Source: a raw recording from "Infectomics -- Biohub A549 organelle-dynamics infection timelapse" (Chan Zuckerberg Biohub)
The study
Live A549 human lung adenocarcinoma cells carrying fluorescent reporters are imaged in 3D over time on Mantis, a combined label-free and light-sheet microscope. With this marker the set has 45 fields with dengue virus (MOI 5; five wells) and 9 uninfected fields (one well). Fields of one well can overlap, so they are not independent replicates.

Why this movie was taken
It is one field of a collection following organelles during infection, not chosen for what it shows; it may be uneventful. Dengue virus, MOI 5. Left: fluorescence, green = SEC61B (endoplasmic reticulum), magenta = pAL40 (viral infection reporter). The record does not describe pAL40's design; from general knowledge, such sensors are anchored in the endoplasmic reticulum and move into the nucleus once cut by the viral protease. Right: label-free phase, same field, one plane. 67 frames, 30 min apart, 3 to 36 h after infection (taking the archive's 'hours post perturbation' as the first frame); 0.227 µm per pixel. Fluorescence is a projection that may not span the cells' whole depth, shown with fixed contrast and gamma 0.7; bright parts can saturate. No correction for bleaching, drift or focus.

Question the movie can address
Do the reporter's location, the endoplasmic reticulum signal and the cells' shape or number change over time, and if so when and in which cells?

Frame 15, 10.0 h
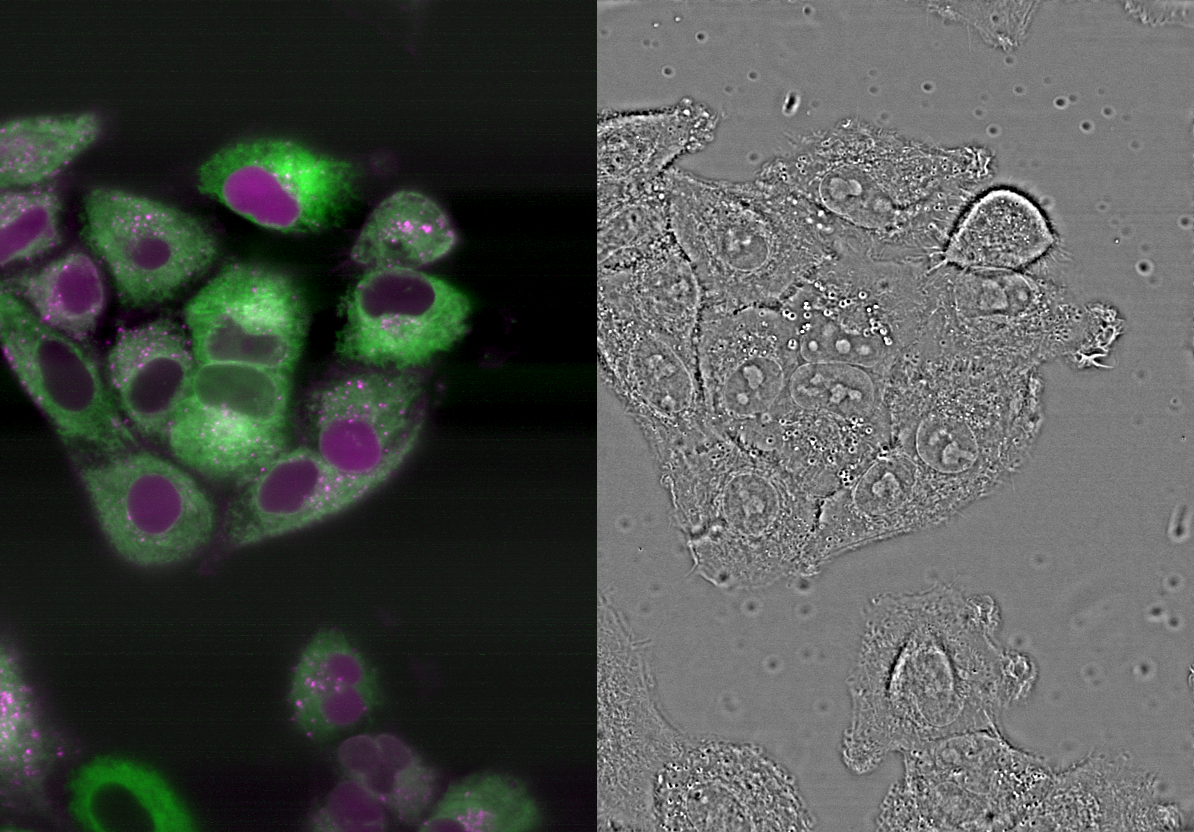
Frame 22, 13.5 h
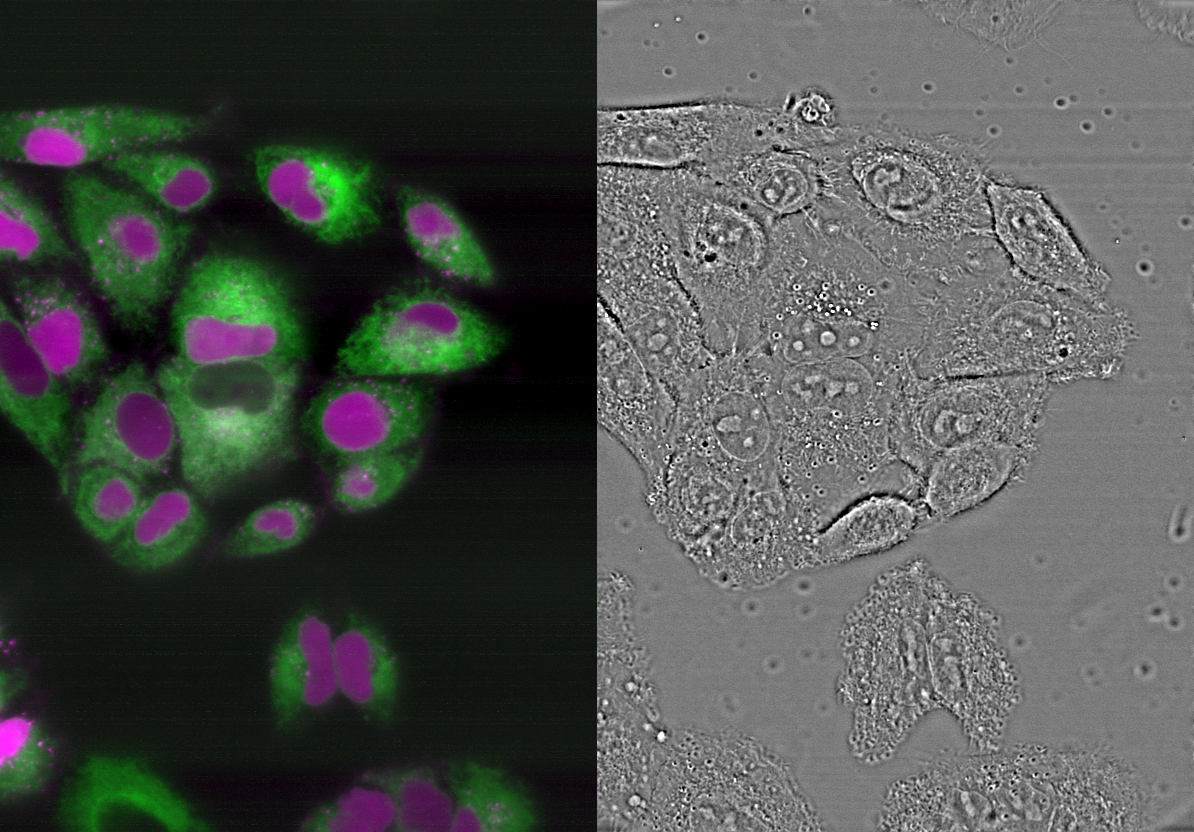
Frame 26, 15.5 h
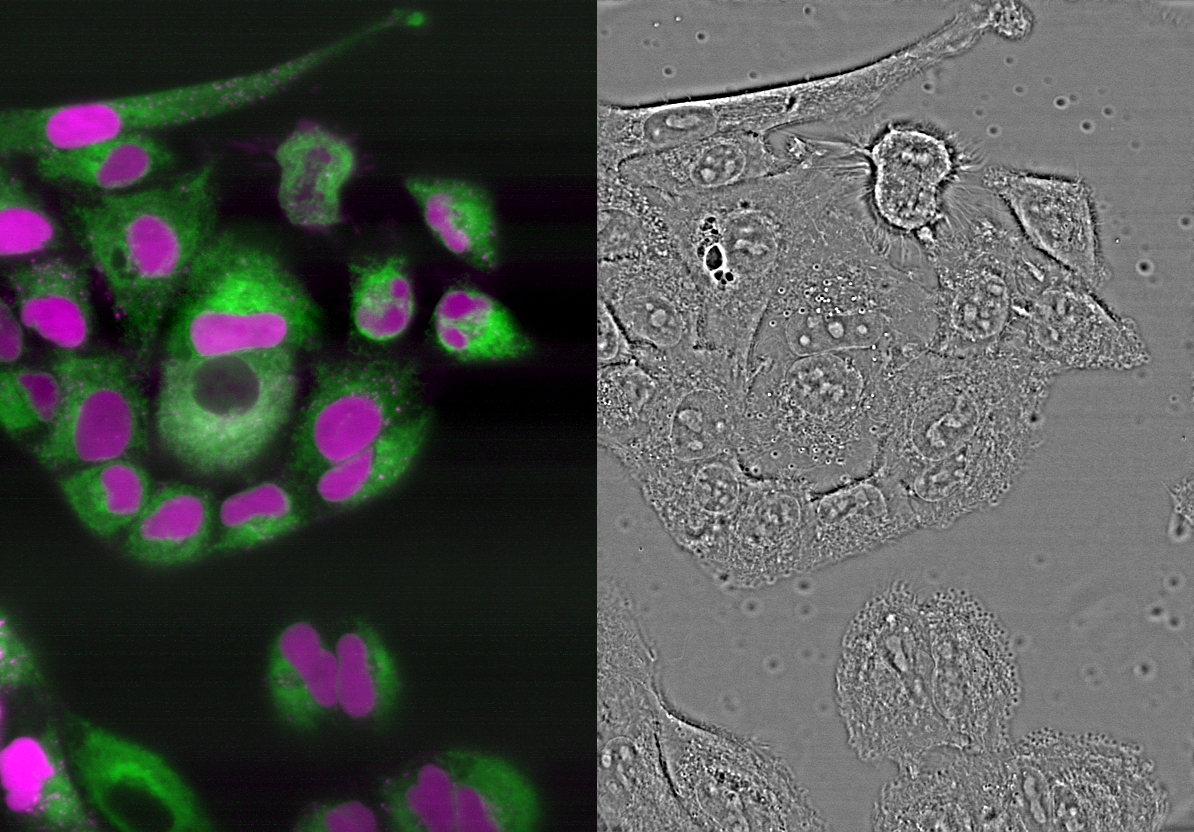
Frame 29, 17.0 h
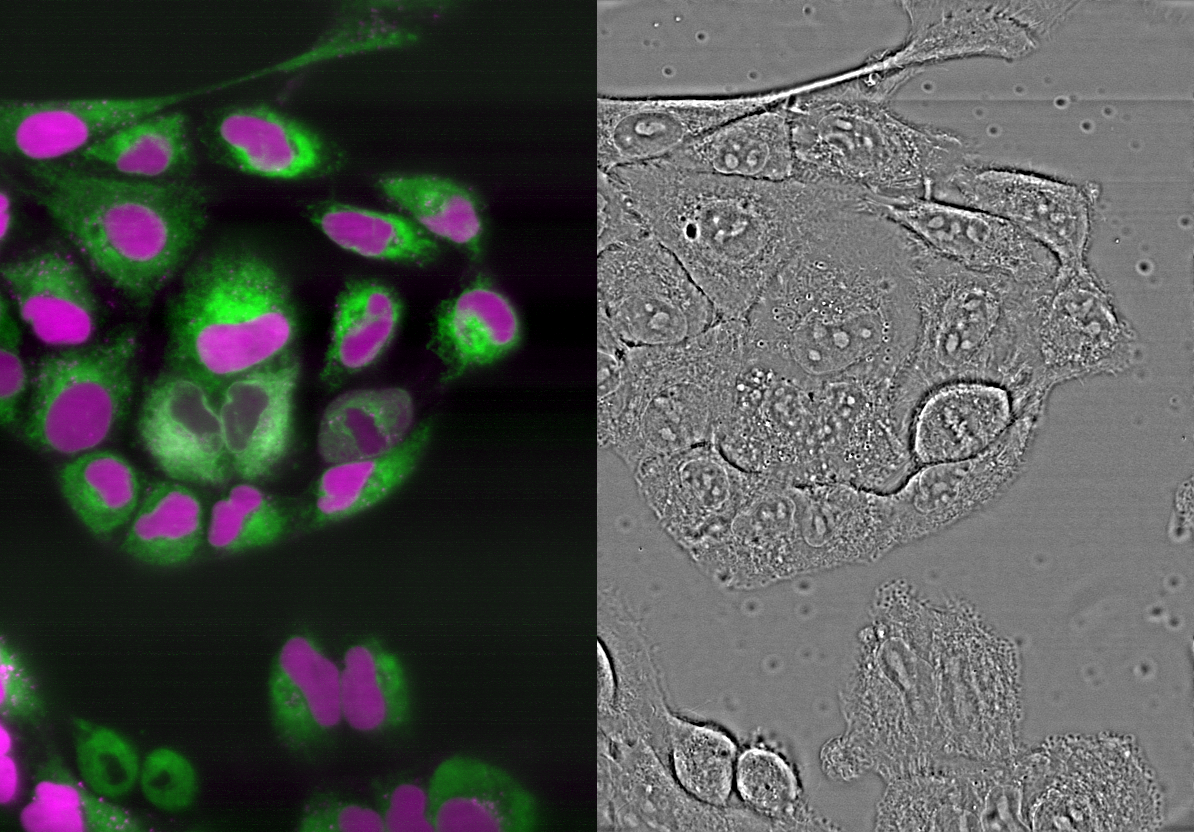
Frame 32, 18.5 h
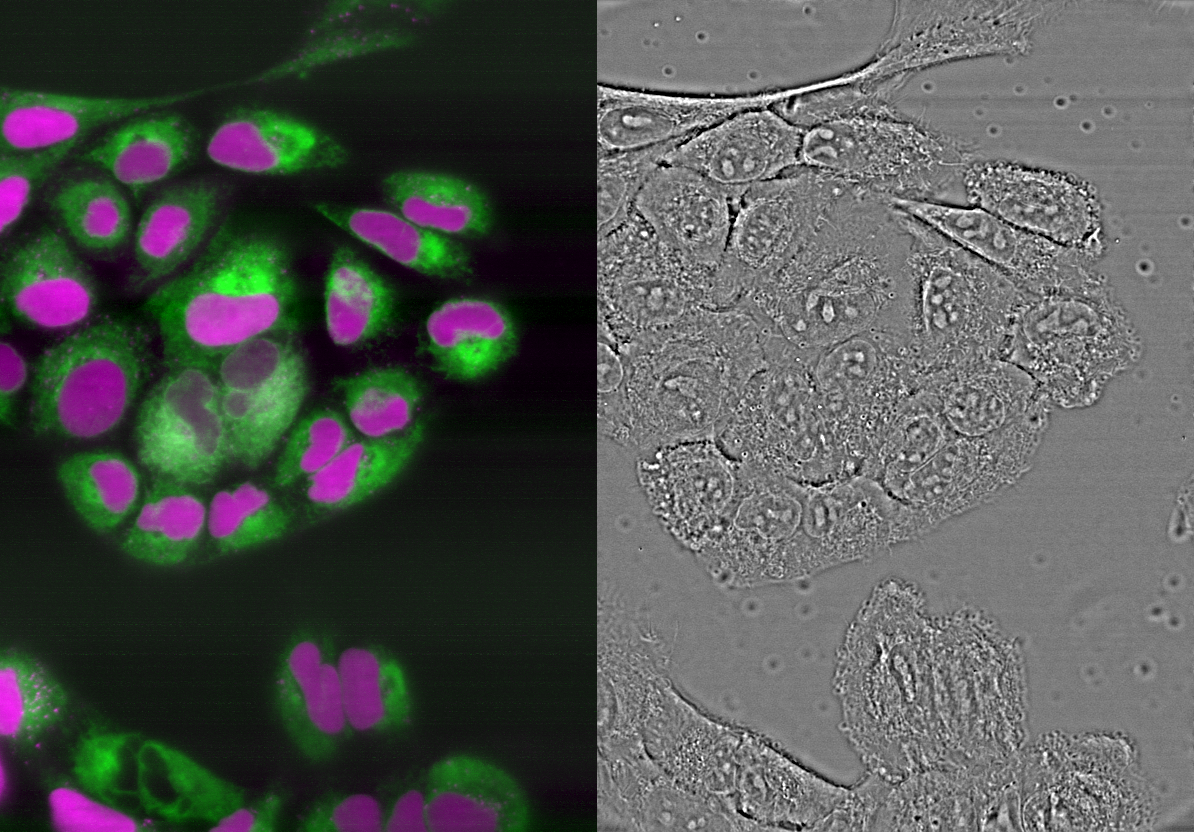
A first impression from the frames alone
Cells with nuclear reporter finish one division, but no followed daughter is seen to divide again. Frames: about a dozen divisions fall between 8 and 18.5 h, then only two (left interior cell by 23 h, upper central cell by 27 h), and none is clear from 27.5 to 36 h. The last two dividers appear to be cells that had not divided earlier. No followed daughter was seen to divide again, including the pair born at 12 h below the island, which had 24 h. The background comparison says uninfected fields keep dividing late. Inference: infection may allow a committed cycle to finish, even many hours after pAL40 loading, but delay or block the next one. Alternatives are chance in one field, normal cycle length, and daughters leaving through the left edge.

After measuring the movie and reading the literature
Few second divisions seen in dengue-infected cells
In this dengue-infected field 14 or so cells divide once and no daughter is seen dividing again by 36 hours, while some daughters in two uninfected fields do; another infected well still has late divisions, one of which may be a second one.

First, what is missing or contrary. The claim that infected daughters do not divide again needs equal follow-up of lineages in many fields, which was not done; all controls come from one well; and infected well B2 has two late divisions in reporter-positive cells, at about 28 and 31 h. One of these may be a second division: its track starts near 6 h as a small nucleus moving away from a neighbour. Pictures were unavailable, so this is unresolved.

The observation itself is confirmed. In the main field about twelve cells divide between 8 and 18.5 h, two more by 23 and 27 h, and none is seen from 27.5 to 36 h (nuclear measurements). The isolated pair born at 12 h does not redivide in 24 h (0 of 2). Other daughters were not all tracked; the statement for them rests on seeing no mitosis in the frame.

A visible protease signal does not stop a mitosis. The upper central cell has nuclear reporter from about 12 h and divides at 26.5-27 h.

Two uninfected fields viewed frame by frame have about 5 and about 14 mitoses after 27.5 h, and real second divisions: both daughters of a 5-5.5 h division after about 15 and 17 h, and a daughter of a distinctively coloured cell after about 23 h. Other uninfected daughters did not redivide, so absence in one infected field is weak evidence.

Infected well B4 repeats the pattern with longer follow-up: 0 of 8 followed daughters born at 5-9 h redivide; about five survive undivided for 27-31 h and three die. Its one late mitosis is in a cell not seen to divide earlier. A3 cannot tell.

An automatic detector does not settle the matter. After 27.5 h its looser counts are 8, 7, 6 and 4 in infected fields and 4 and 22 in controls; it also fires on dying cells. The contrast rests on reading by eye and largely on one dense control field.

The best-supported reading is fewer late mitoses in the two infected fields read by eye, probably from slower or stopped cycling plus death. A strict limit of one division is possible but less likely. Ordinary cycle length explains part of the main field. Cause and cell-cycle phase are untested.

The record has no paper. The nearest opened papers, live reporters for dengue (PMC9640912) and Zika (PMC5850402), give no division histories in the passages read. Reduced proliferation in Zika-infected neural progenitors is reported in an abstract (PMC5180086). This is a plausible new case of a known kind.

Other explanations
1. Normal cycle length and short follow-up: most main-field births fall at 12-18.5 h, leaving 17-24 h, at or below one A549 cycle (about 20-24 h, general knowledge). For: control non-redividers; few late divisions in A2-000002. Against: control redivisions after 15-23 h; B4 daughters undivided for 27-31 h. Surely explains many main-field cases; about 25% as the full explanation.
2. Death and exit of daughters. For: blebbing deaths in main (24.5, 27.5, 32, 34.5 h) and B4 (13, 24, 25.5, 28 h). Against: 19 segmented nuclei remain in main at 36 h, none seen in mitosis late. Contributory; about 5% alone.
3. Well effect or local differences in density rather than virus: all controls are one well. Crowding is unlikely, since the denser control field divides most. About 10%.
4. Missed mitoses at 30 min sampling or at the frame edges: known mitoses lasted 1-2 frames and were visible. Below 5%.

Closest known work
Nearest opened: PMC9640912 (passages opened), an ER-anchored dual reporter for live DENV imaging in U2OS, with nuclear reporter rising over 20-24 h. Same kind of assay; other cell line, and the search for division, mitosis, daughter and proliferation terms returned no passage on cell division. What is left as new is only the division histories of reporter-positive dengue-infected A549 cells.
PMC5850402 (passages opened): NLS-GFP Zika reporter, A549 lines included; nuclear entry from 8-12.5 h and time to apoptosis. It proposes the reporter for studying mitosis, which it says Zika can disrupt; no division data in the passages returned.
Not opened, abstracts only: PMC5180086, Zika reduces proliferation and causes mitosis abnormalities in human neural progenitors, the same general effect in another virus and cell type. PMC9093132, Zika mitotic catastrophe with DNA damage. PMC3360651, RSV matrix protein slows A549 growth with G1 arrest. PMC10653888, translation arrest in DENV4 infection, a possible mechanism.
Ten searches found no lineage-level dengue study; work outside the open collection was not reachable.

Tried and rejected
Tests the claim needs and their state. (a) Redivision by uninfected daughters: run, positive. (b) Same in other infected wells: run by eye in B4 only. (c) Origin of B2's late dividers: run by back-tracking, unresolved. The 28 h divider's track starts at 6 h as a small nucleus (75, x10 px) with a neighbour 24 display px away that is then 42 and 57 away: a birth, or just reporter crossing threshold. The 31 h divider traces to 10.5 h, with no birth seen but passing near other nuclei. (d) Survival analysis with equal follow-up over all fields: not run (a check was an empty placeholder); no significance is claimed. (e) Cell-cycle phase: cannot be run here.
Rejected: raw detector counts as mitosis rates (false hits on dying cells); paired track starts as divisions; the automatic dispersal list, which mixes real divisions with crossing nuclei (B2 also lists unverified events at 19.5 and 26.5 h). Viewing A3 was refused, so B2, opened last, was never viewed either.
Display effects: the projection, fixed contrast and saturation can hide a dim nucleus, but mitoses were read also in the separate phase panel, so they are unlikely to create the absence. Cropping to one field can hide exits. Stills were reduced in size, but no frames were skipped in the five... movies viewed by eye: main, B4 and both controls (four in all).

